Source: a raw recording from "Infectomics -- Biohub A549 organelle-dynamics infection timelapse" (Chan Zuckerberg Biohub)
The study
Live A549 human lung adenocarcinoma cells carrying fluorescent reporters are filmed on Mantis, a correlative label-free and light-sheet microscope, to follow organelles during flavivirus infection. With this marker, 45 fields with Zika virus (MOI 5) and 9 uninfected fields (well A2) were recorded.

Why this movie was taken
It is one Zika-infected field of this collection, not chosen for its content, so it may be uneventful. Left: fluorescence, green = SEC61B (endoplasmic reticulum), magenta = pAL17 (viral infection reporter). From general knowledge, not the record, such sensors are anchored in the ER and move into the nucleus once cut by the viral protease. Right: label-free phase of the same field, one plane. 57 frames, 30 min apart, 5 to 33 h after infection (taking the archive's 'hours post perturbation' as the first frame); virus was added before filming. 0.260 µm per pixel. Frame 9 is empty and shown black. Fluorescence is a projection that may not span the cells' depth, shown with gamma 0.7 and fixed contrast; the brightest parts can saturate. Bleaching, drift and focus are uncorrected. Fields of one well may overlap.

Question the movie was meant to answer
Do ER appearance, reporter location and cell shape change during Zika infection, and if so when and in which cells?

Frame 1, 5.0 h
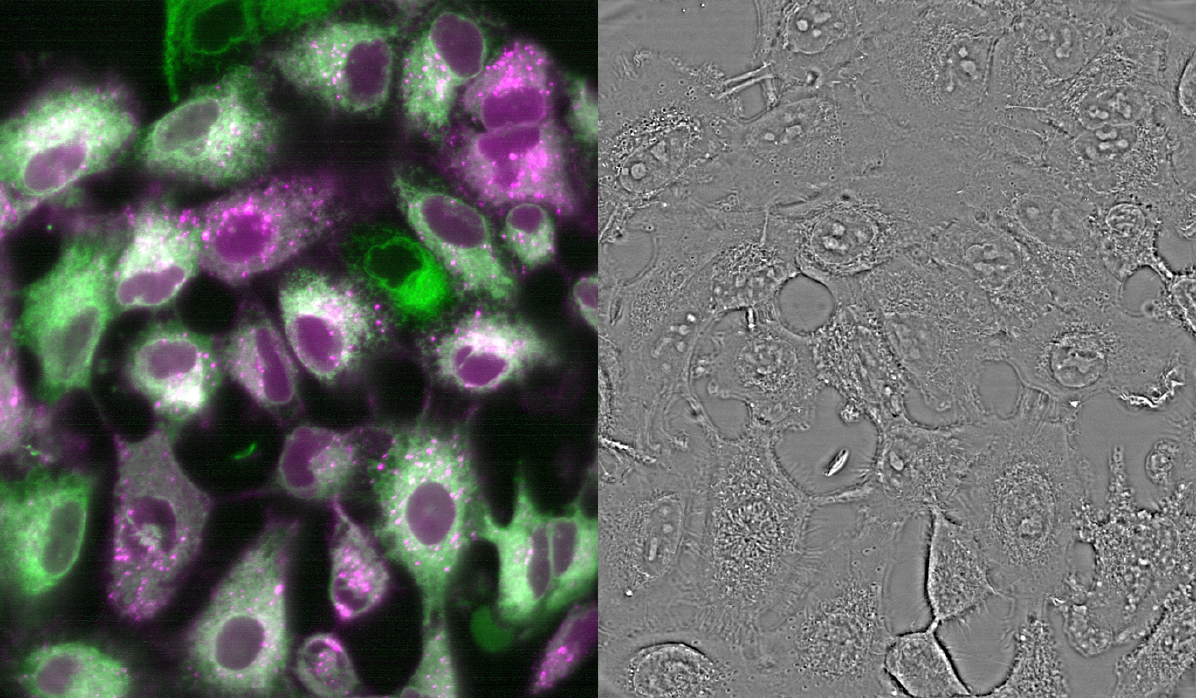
These A549 cells form a patchy epithelial sheet, each filled with endoplasmic reticulum (ER), the membrane network where secretory and membrane proteins are made. SEC61B, part of the ER translocon, marks it as a mesh that thins toward the cell edge and continues into the nuclear envelope. Zika virus depends on this organelle: its polyprotein is made and cut at the ER, and in other studies infection remodels ER membranes into replication compartments, often beside the nucleus. If pAL17 works as such sensors generally do, viral protease should release it from the ER into the nucleus, so the movie can time protease activity against ER and shape changes.

At 5 h most cells are flat and spread, with clear nucleoli in phase and an intact-looking ER, often denser on one side of the nucleus. Reporter expression is uneven: one central cell shows SEC61B with almost no pAL17, so it cannot report infection. In most others pAL17 overlaps the ER, forms puncta (possibly lysosomes or aggregates), and already gives a nuclear signal, strongest in an adjoining pair and a neighbouring cell. That could be early cleavage or baseline leakage. Likewise, indented nuclei beside dense ER may be ordinary A549 variation, so change over time must decide.

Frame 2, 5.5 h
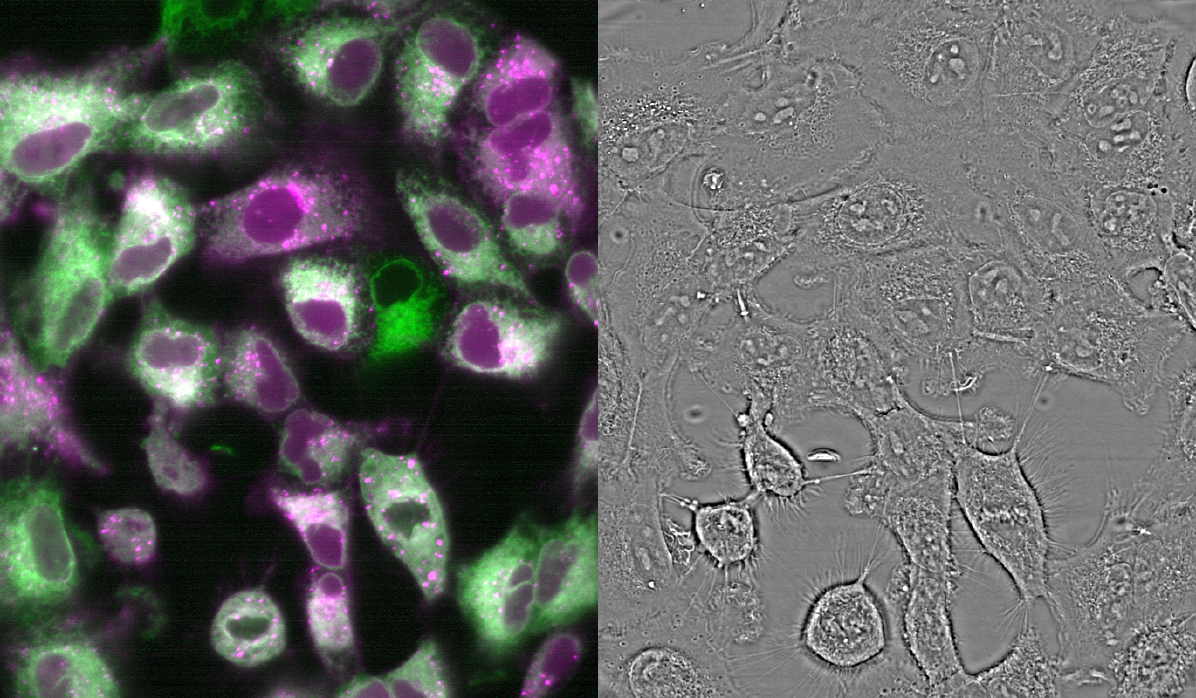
Several cells are dividing, and cell division rather than infection explains the largest changes. Two flat neighbours with pAL17-filled nuclei have drawn in, leaving retraction fibres; both markers now surround a dark zone, bar-like in the rounder cell and irregular in the other. This fits nuclear envelope breakdown, with condensed chromosomes and spindle excluding the ER, probably at metaphase and slightly earlier. The nuclear pAL17 has apparently mixed with the cytoplasm.

To their left, a broad cell with an uneven nucleus has been replaced by two small rounded cells, probably its daughters. Nearby, a compact pair joined at 5.0 h has flattened, and its nuclei are smooth and pAL17-filled, as if daughters were rebuilding nuclei and importing reporter again.

Nuclear pAL17 can therefore fall and return with mitosis, so rounding or its loss alone cannot indicate infection. Interphase cells elsewhere show no clear shift in reporter or ER.

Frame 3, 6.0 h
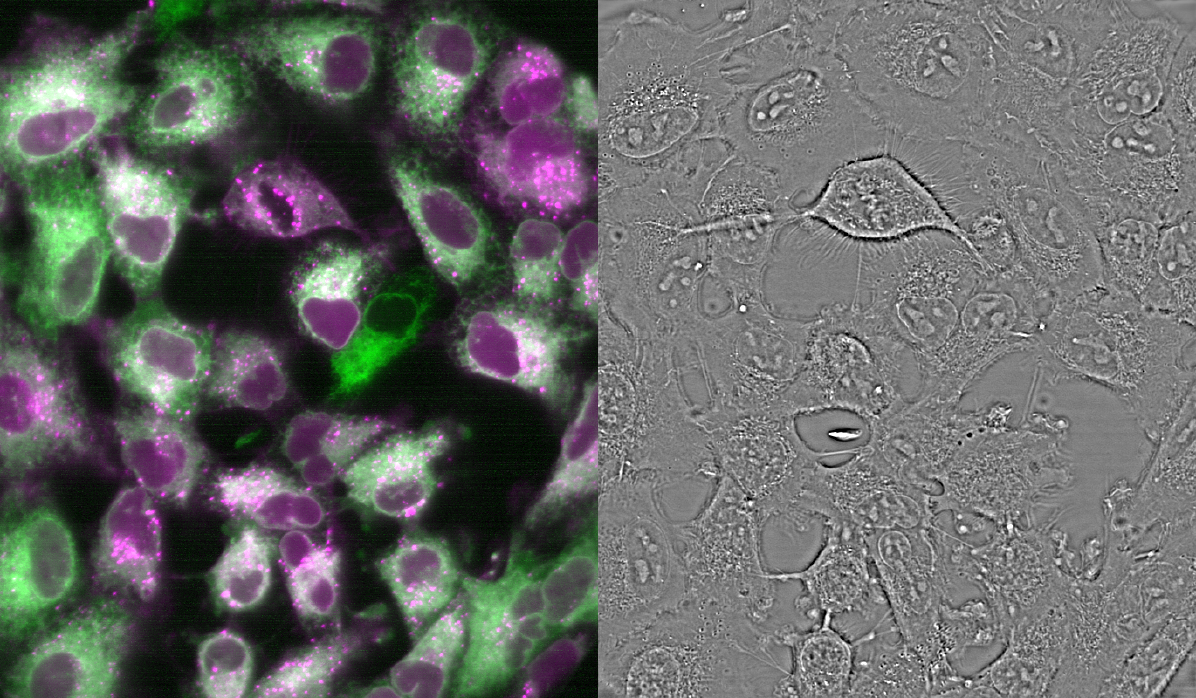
Mitosis has finished in both cells that had lost their nuclear boundaries. Each is now replaced by two smaller cells whose nuclei have SEC61B-lined rims, so chromosome separation, nuclear envelope rebuilding and much of the respreading took under 30 min. pAL17 is already back inside these nuclei, but it is patchy and weaker than in many interphase neighbours, as expected if import is still under way. The earlier small rounded pair, further along, has flattened and has more strongly filled nuclei. Together they support the idea that nuclear pAL17 is lost and re-imported through division, probably from a pool already free of the ER, whether cleaved or leaked.

The pAL17-rich, SEC61B-poor cell above them has now entered mitosis. It has drawn in on retraction fibres, its filled nucleus is gone, and reporter and puncta surround a dark bar, probably the metaphase chromosomes.

Interphase cells show no consistent new nuclear reporter or ER rearrangement, so infection remains unresolved; continued division shows at least these cells are still cycling.

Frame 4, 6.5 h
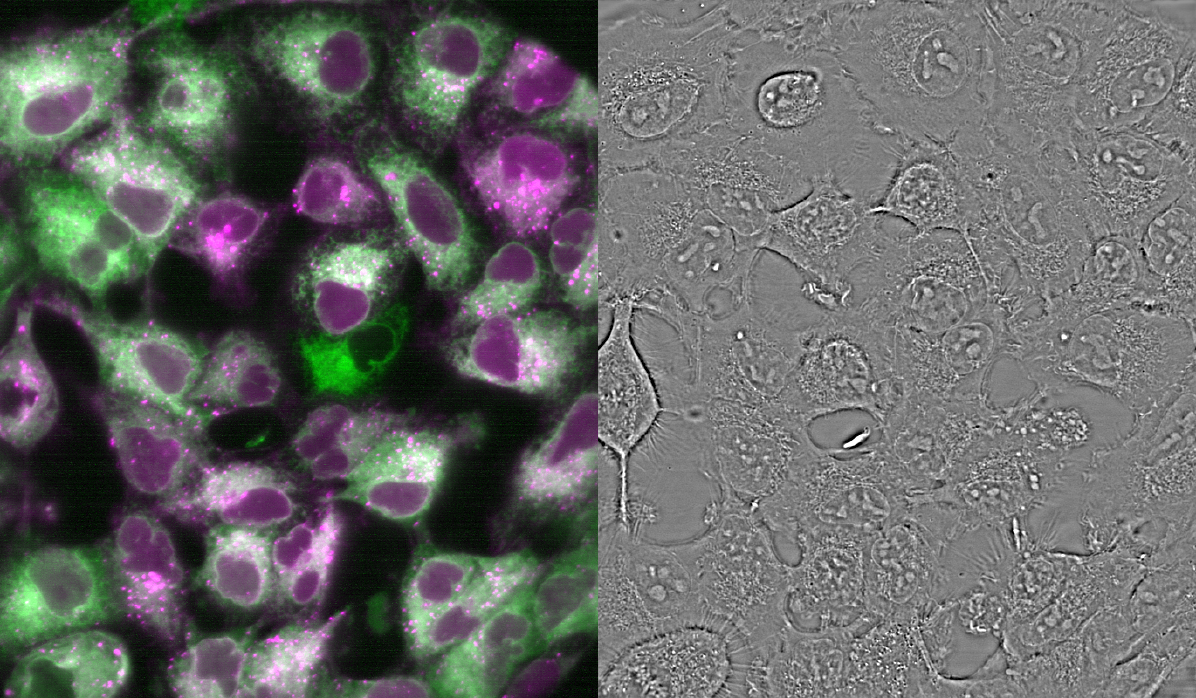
The pAL17-rich cell has completed mitosis. Its dark metaphase zone is gone, and two smaller, partly spread cells now each hold a pAL17-filled nucleus. Separation, envelope rebuilding and substantial reporter import therefore fit within 30 min, again favouring re-import of an already soluble pool over new cleavage by viral protease. The puncta that surrounded the chromosomes now gather beside each daughter nucleus. If they are lysosomes, this is probably regrouping around the centrosome as interphase microtubules return.

A neighbour at the left edge has begun the same sequence: its pAL17-filled nucleus has given way to an irregular dark zone, and the cell has drawn in on long retraction fibres. Another cell at the lower left has also contracted, with an elongated ER-free zone that fits condensed chromosomes.

A SEC61B-rich cell's single oval nucleus now appears as two rounded lobes. Folding or squeezing by its neighbour is more likely than a full division in 30 min. Elsewhere, interphase cells show no clear infection-linked change in reporter or ER.

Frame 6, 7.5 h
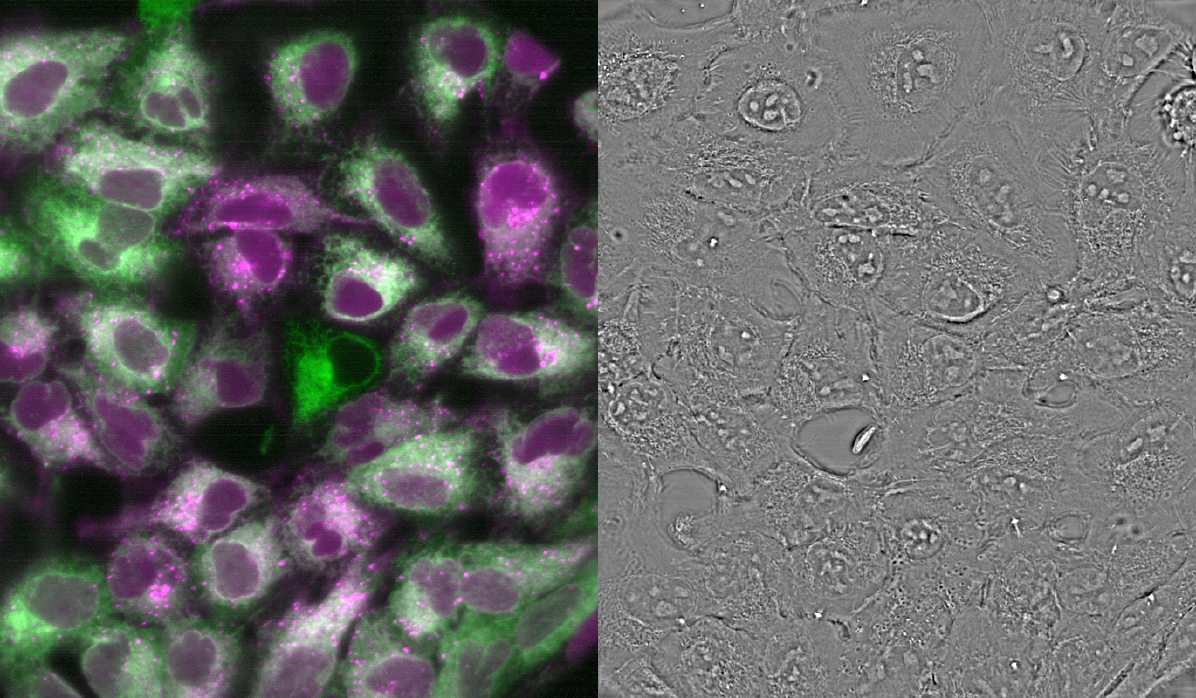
The recently dividing cells are completing mitosis and returning to interphase. At the left edge, the cell that had contracted onto retraction fibres is replaced by two spread neighbours with pAL17-filled nuclei, visible by 7.0 h. The lower-left cell also regains a SEC61B-rimmed nucleus containing pAL17, though a sister cannot be identified confidently. The daughters of the pAL17-rich cell flatten and lie alongside each other, their nuclei enlarging, so that reporter pool survives division.

Nuclear indentations prove reversible: the SEC61B-rich, pAL17-poor cell's notched nucleus becomes smoothly oval by 7.0 h as contact with its neighbour's nucleus is lost, which favours mechanical squeezing over viral remodelling. Below it, another cell spreads while its nucleus grows paler in pAL17, probably through flattening and dilution or overlying ER, opposite to the rise expected from protease cleavage.

A rounded, granular cell appears at the right edge, but is too cropped to separate mitosis from death. No infection-linked change is clear.

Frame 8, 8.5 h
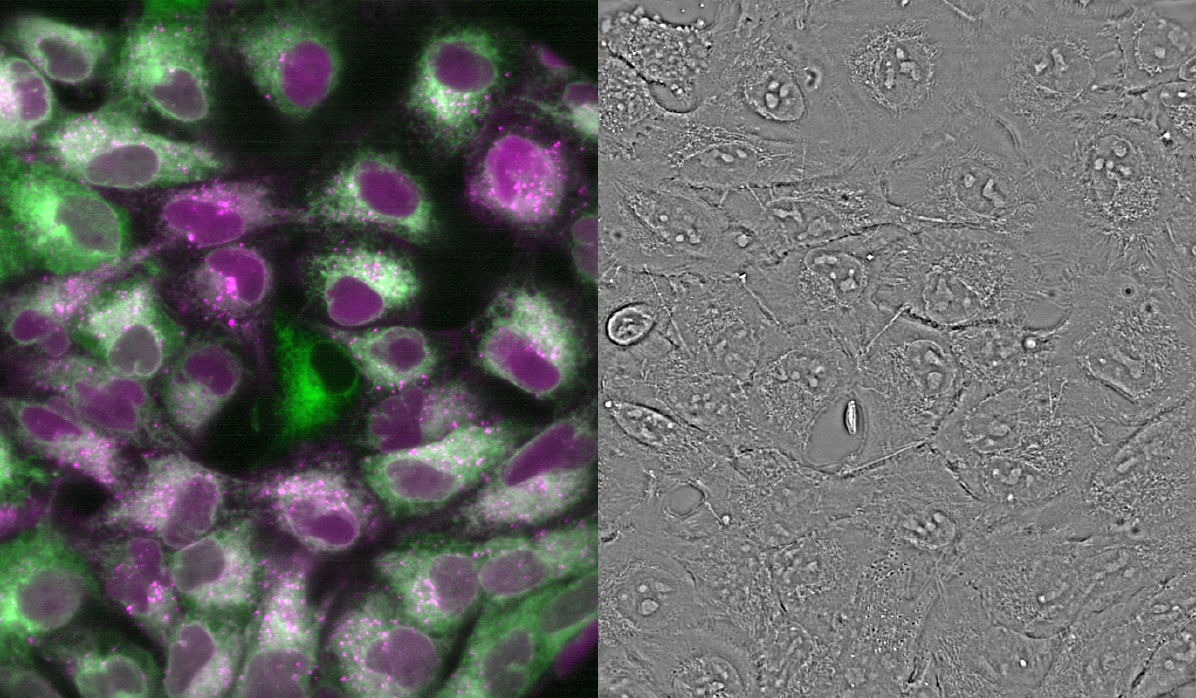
The upper-left cell passes through mitosis within an hour, so this population is still cycling at 8.5 h. By 8.0 h it has rounded up on dense retraction fibres, and both markers surround a dark zone, as expected if the nuclear envelope has broken down around condensed chromosomes. By 8.5 h two smaller cells stand in its place, both with SEC61B-rimmed nuclei already containing pAL17, again favouring re-import of a soluble pool. The granular cell at the right edge has flattened and shows nuclei, which favours mitosis over death.

Nuclear shape stays labile without division: the two-lobed nucleus of the SEC61B-rich left-hand cell is again a single smooth oval, supporting folding, and the pAL17-poor cell's nucleus notches at 8.0 h and smooths again.

A small refractile cell at the left edge has a compact, lobed nucleus that retains pAL17. That argues against metaphase; it may be detaching or contracting.

A first interphase gain may be starting. In the upper central cell, nuclear pAL17 rises from about half its ER level at 6.5 h to about 0.8 at 8.5 h without division, and the pAL17-rich upper-right cell gains too. Most cells have barely moved, and the field as a whole is not yet clearly apart from uninfected fields, so early cleavage is possible but unproven. No lasting ER remodelling is visible.

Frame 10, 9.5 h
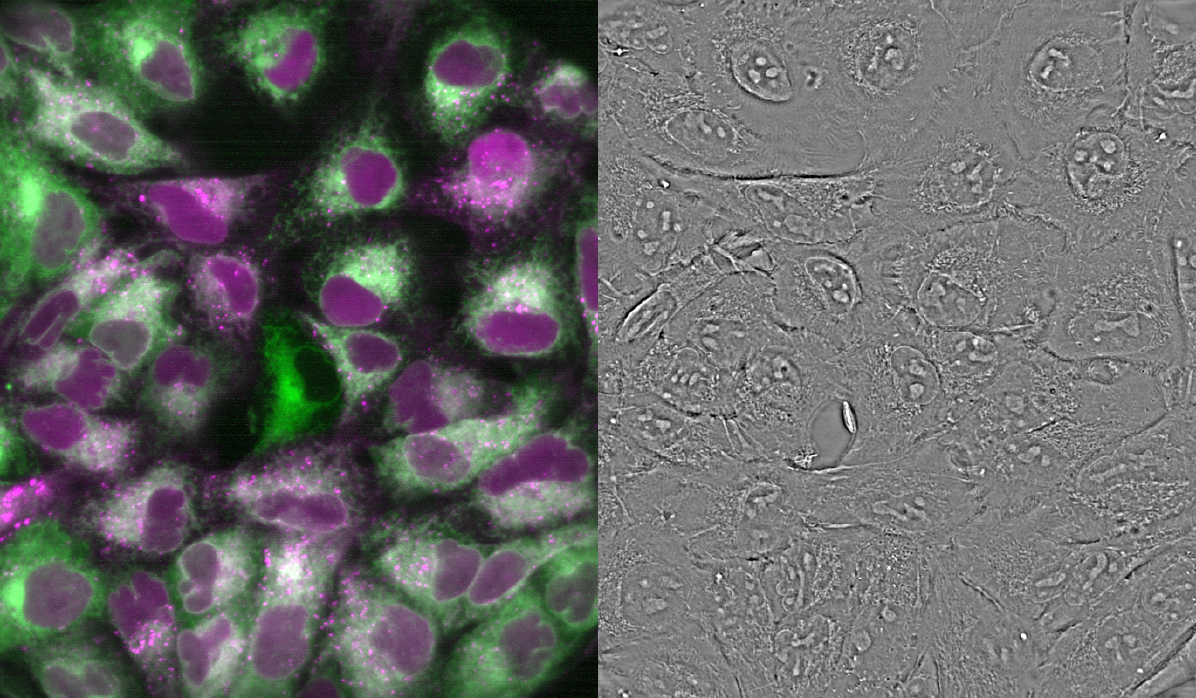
Viral protease is probably becoming active across much of the sheet, because pAL17 now begins to leave the ER. Between 8.5 and 9.5 h the reporter around the nuclei falls by about a third while SEC61B changes little, and the typical nuclear-to-ER ratio rises from about 1.1 to 1.4; uninfected fields stay below about 1.2 at 9.5 h. The upper central cell now has as much pAL17 in its nucleus as in its ER. In the small cell beside the pAL17-poor cell and in the right-hand cell, ER no longer overlies the nucleus, which adds to the filled look, but geometry alone would not lower ER reporter selectively. The pAL17-poor nucleus stays dark, as it must without reporter.

The sheet meanwhile respreads, with no cell clearly in mitosis at 9.5 h. The upper-left granular daughter has flattened and holds a broad, evenly filled nucleus. The small refractile cell at the left edge is now elongated, with a long pAL17-positive nucleus, so it was contracting rather than detaching.

In the lower daughter of the pAL17-rich division, the dense reporter cluster beside the nucleus has largely dispersed, which suits mobile lysosomes or other vesicles better than a fixed viral compartment. Dense juxtanuclear ER persists without a clear new form.

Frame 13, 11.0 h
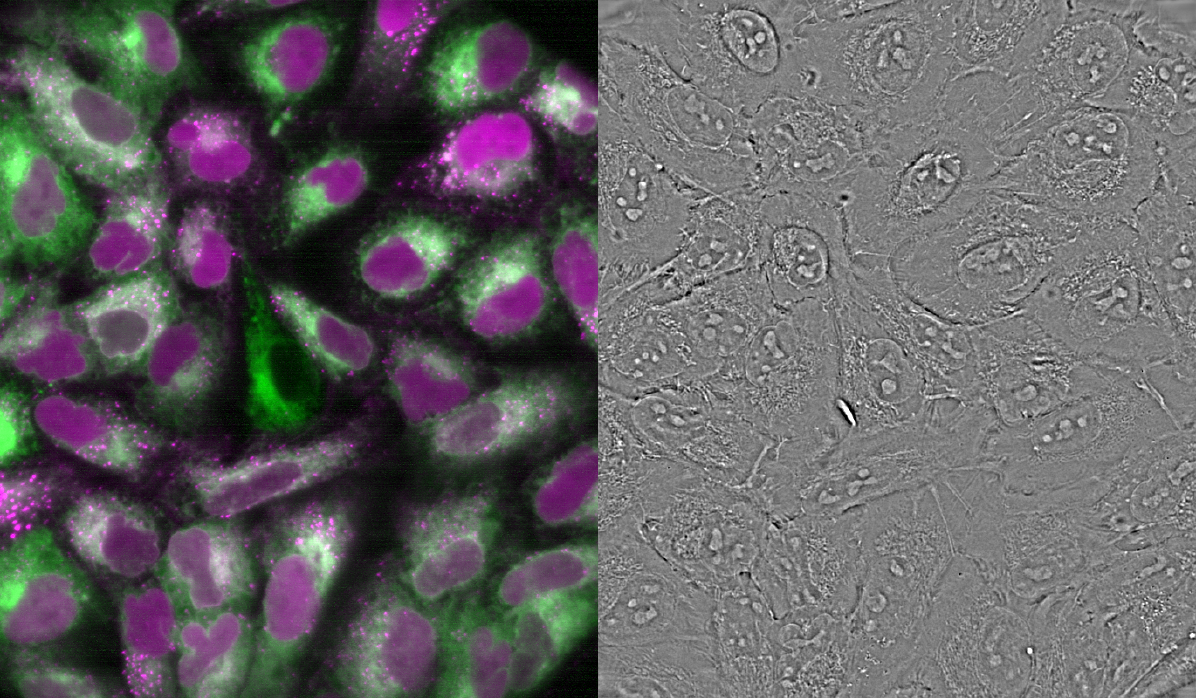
Reporter release is now a field-wide shift. The typical nucleus holds about twice as much pAL17 as the surrounding ER at 11.0 h, up from about 1.4 times at 9.5 h, as nuclei brighten and the ER keeps losing reporter, while uninfected fields stay below or near 1. That is what cleavage of an ER-anchored reporter should do. Cells differ: two keep pale nuclei and reporter-rich ER.

The ER begins to change after the reporter does. The upper central cell reached equal nuclear and ER pAL17 by 9.5 h; its smooth nucleus then develops a deep notch by 10.5 h, filled by dense SEC61B-marked ER, as the cell contracts to one side. No neighbour presses there, so squeezing from outside fits poorly. In other studies Zika replication compartments gather beside the nucleus, but contraction could do the same. At the left edge, part of a very bright, compact SEC61B mass enters view, perhaps a cell further along.

The pAL17-rich upper-right nucleus brightens and indents while larger puncta collect beside it, and the pAL17-rich daughter at upper left gains a small nuclear lobe or fragment.

The cells also migrate, with no clear mitosis. The pAL17-poor cell narrows into a wedge with a long ER-filled process, its companion elongates beside it, and the broad cell below becomes spindle-shaped, as adhesion and cytoskeletal tension shift.

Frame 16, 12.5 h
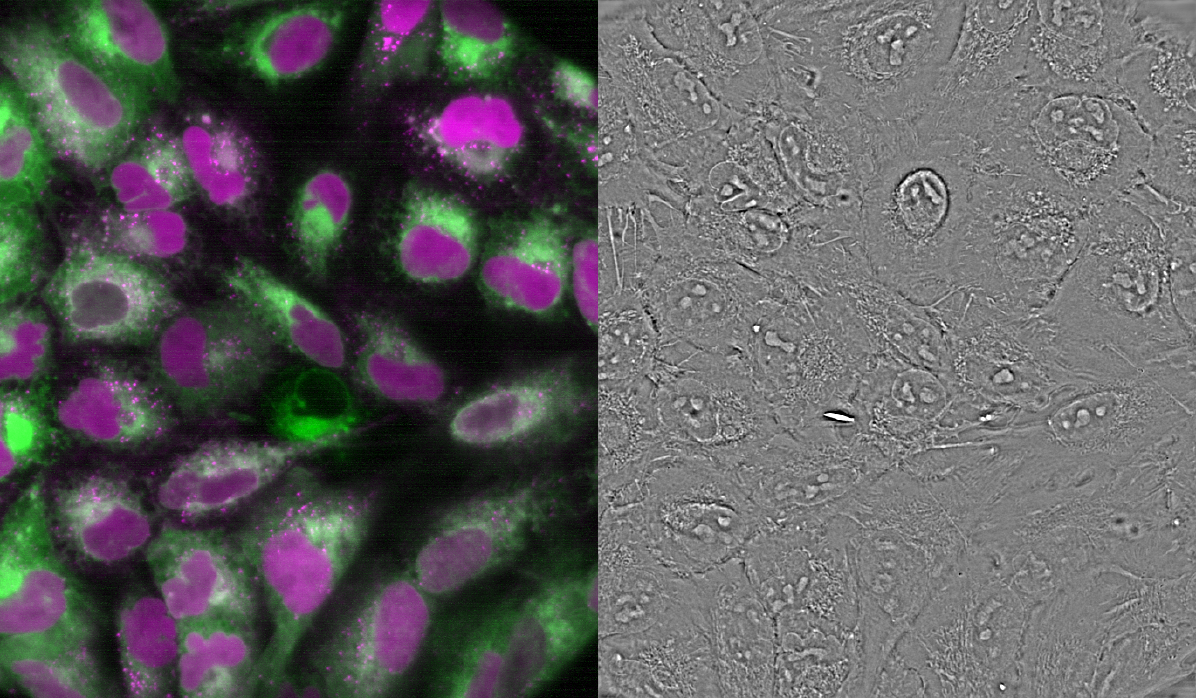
Reporter release continues across the field: by 12.5 h the typical nucleus holds about three times as much pAL17 as its ER, against about two at 11.0 h, and uninfected fields have not moved. Coordinated gain without division makes viral protease the best reading, although a few cells still keep pale nuclei.

Several interphase nuclei now also bend around dense juxtanuclear ER, extending what began in the upper central cell, whose notch has lasted two hours. At lower left, a smooth oval nucleus notches by 11.5 h and becomes lobed by 12.0 h; the neighbour of the pale-nucleus cell turns kidney-shaped around an ER patch, and the pAL17-rich upper-right cell cups a compact ER mass. At the left edge a cell already carries a compact, very bright SEC61B ball by 11.5 h, the first in the field. In A549 cells Zika replication vesicles and modified ER gather at the microtubule-organising centre (PMC13288479), so centrosomal pulling and viral remodelling may be one process. However, the kidney-shaped nucleus stays flattened while its ER patch loosens by 12.5 h, and contraction could produce similar shapes.

The upper-left nuclear lobe appears joined to a curved nucleus, making a separate fragment less likely.

The pAL17-poor cell withdraws its long process between 11.5 and 12.0 h and rounds up; its continuous SEC61B-lined nuclear envelope argues against metaphase.

